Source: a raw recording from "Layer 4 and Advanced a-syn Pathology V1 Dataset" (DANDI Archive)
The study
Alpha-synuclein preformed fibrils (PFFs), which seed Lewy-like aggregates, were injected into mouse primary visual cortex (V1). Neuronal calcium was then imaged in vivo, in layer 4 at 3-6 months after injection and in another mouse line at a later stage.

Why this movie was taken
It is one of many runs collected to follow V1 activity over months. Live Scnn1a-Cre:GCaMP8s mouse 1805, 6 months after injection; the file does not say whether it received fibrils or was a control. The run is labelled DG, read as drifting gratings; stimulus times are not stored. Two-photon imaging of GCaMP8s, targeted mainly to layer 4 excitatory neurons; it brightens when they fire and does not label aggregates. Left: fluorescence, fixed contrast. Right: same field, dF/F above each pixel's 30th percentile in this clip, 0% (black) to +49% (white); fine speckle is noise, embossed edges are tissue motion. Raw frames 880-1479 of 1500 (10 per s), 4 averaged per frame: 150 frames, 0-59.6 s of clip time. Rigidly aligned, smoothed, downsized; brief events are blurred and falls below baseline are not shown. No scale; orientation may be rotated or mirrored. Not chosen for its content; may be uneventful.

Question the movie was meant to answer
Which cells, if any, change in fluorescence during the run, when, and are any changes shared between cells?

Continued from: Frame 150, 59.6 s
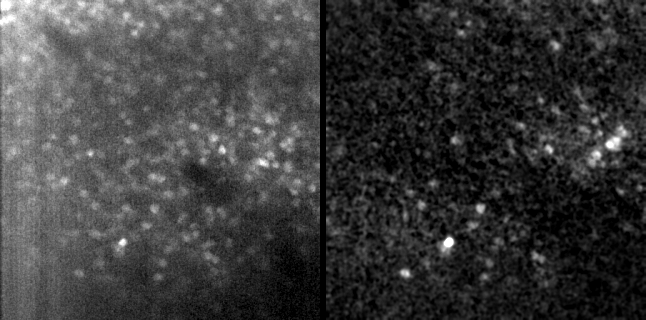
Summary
Layer 4 excitatory neurons receive visual thalamic input, excite one another locally and pass signals mainly to layer 2/3. Spiking lets calcium in, so GCaMP8s brightens, then dims as calcium is cleared. Until about 52 s the population was sparsely active, with changing membership and near-silence between diffuse lifts. At 0.0 s a soma beside the gap (probably a vessel) led. By 24.8 s two neurons below the gap dominated; one of them, with a neighbour that joined at 25.2 s, kept firing until about 29 s, through a diffuse lift at 26.8 s. Another soma just above the gap led from 34.8 s, joined by a distant side cell at 36.4 s. Lifts, strong near 27, 35, 39, 42 and 47 s, usually faded within one to two seconds, while selected somata persisted or began firing. From about 52 s activity stayed up between lifts, raw fluorescence rose by about 5%, and the broadest lifts came at 56.4 and 58.8 s. A local cluster built up beyond the gap's flank from 54.0 s and was still active at 59.6 s, when a lower soma was also strong. Shared input plus cell-specific drive fits this. The regular 4 s period points to the grating schedule, but no stimulus record confirms it.

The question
The movie answers this largely. Many individual neurons clearly change. The gap-edge soma is strong at 0.0 s, two lower somata at 24.8 s, the soma above the gap and a side cell at 36.4 s, and another lower soma at 47.2 s. At 59.6 s a flank cluster and a separate lower soma are active. Some changes are shared: several somata are raised together at each of these times, and diffuse lifts brighten the whole field, most in its upper part. The lifts leave the cell pattern in place, raise every part of the field in a smooth gradient and do not track image shift, so neuropil activity explains them better than motion, though a small focus change cannot be fully excluded. Few visits per cell, a clipped display and missing stimulus times leave tuning, repeatable ensembles and any fibril effect unanswered.

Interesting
1. Diffuse lifts recurred every 4.0 s through the clip, holding the same phase, with extras near 1, 21, 42 and 53 s. A 4 s period also appears in another run of this mouse at the same age, more weakly in its 4-month run and in a different mouse, but not in a third mouse. An identical period across separate runs favours a fixed stimulus schedule over arousal, and in layer 2/3 of mouse V1 gratings drive neuropil more reliably than single somata (PMC5519560). Confidence is high for the period, moderate for the cause. Test with stimulus and running logs.

2. Some neurons outlasted the lifts by seconds, as one leader below the gap and its neighbour did from about 25 to 29 s. Tuned thalamic drive or local recurrent excitation could sustain them. Confidence is high for persistence, low for the cause. Test by spike inference, and by silencing cortical spiking while recording thalamic input.

3. Neighbours behaved differently: a close pair changed in opposite directions near 16 s, yet the flank cluster was active together at 59.6 s. Tuning in mouse V1 is locally mixed with weak spatial clustering (PMC4974656), which would allow both. Confidence is moderate, because out-of-focus light may blend cells. Test with neuropil-corrected tuning maps, receptive-field mapping and single-cell photostimulation.

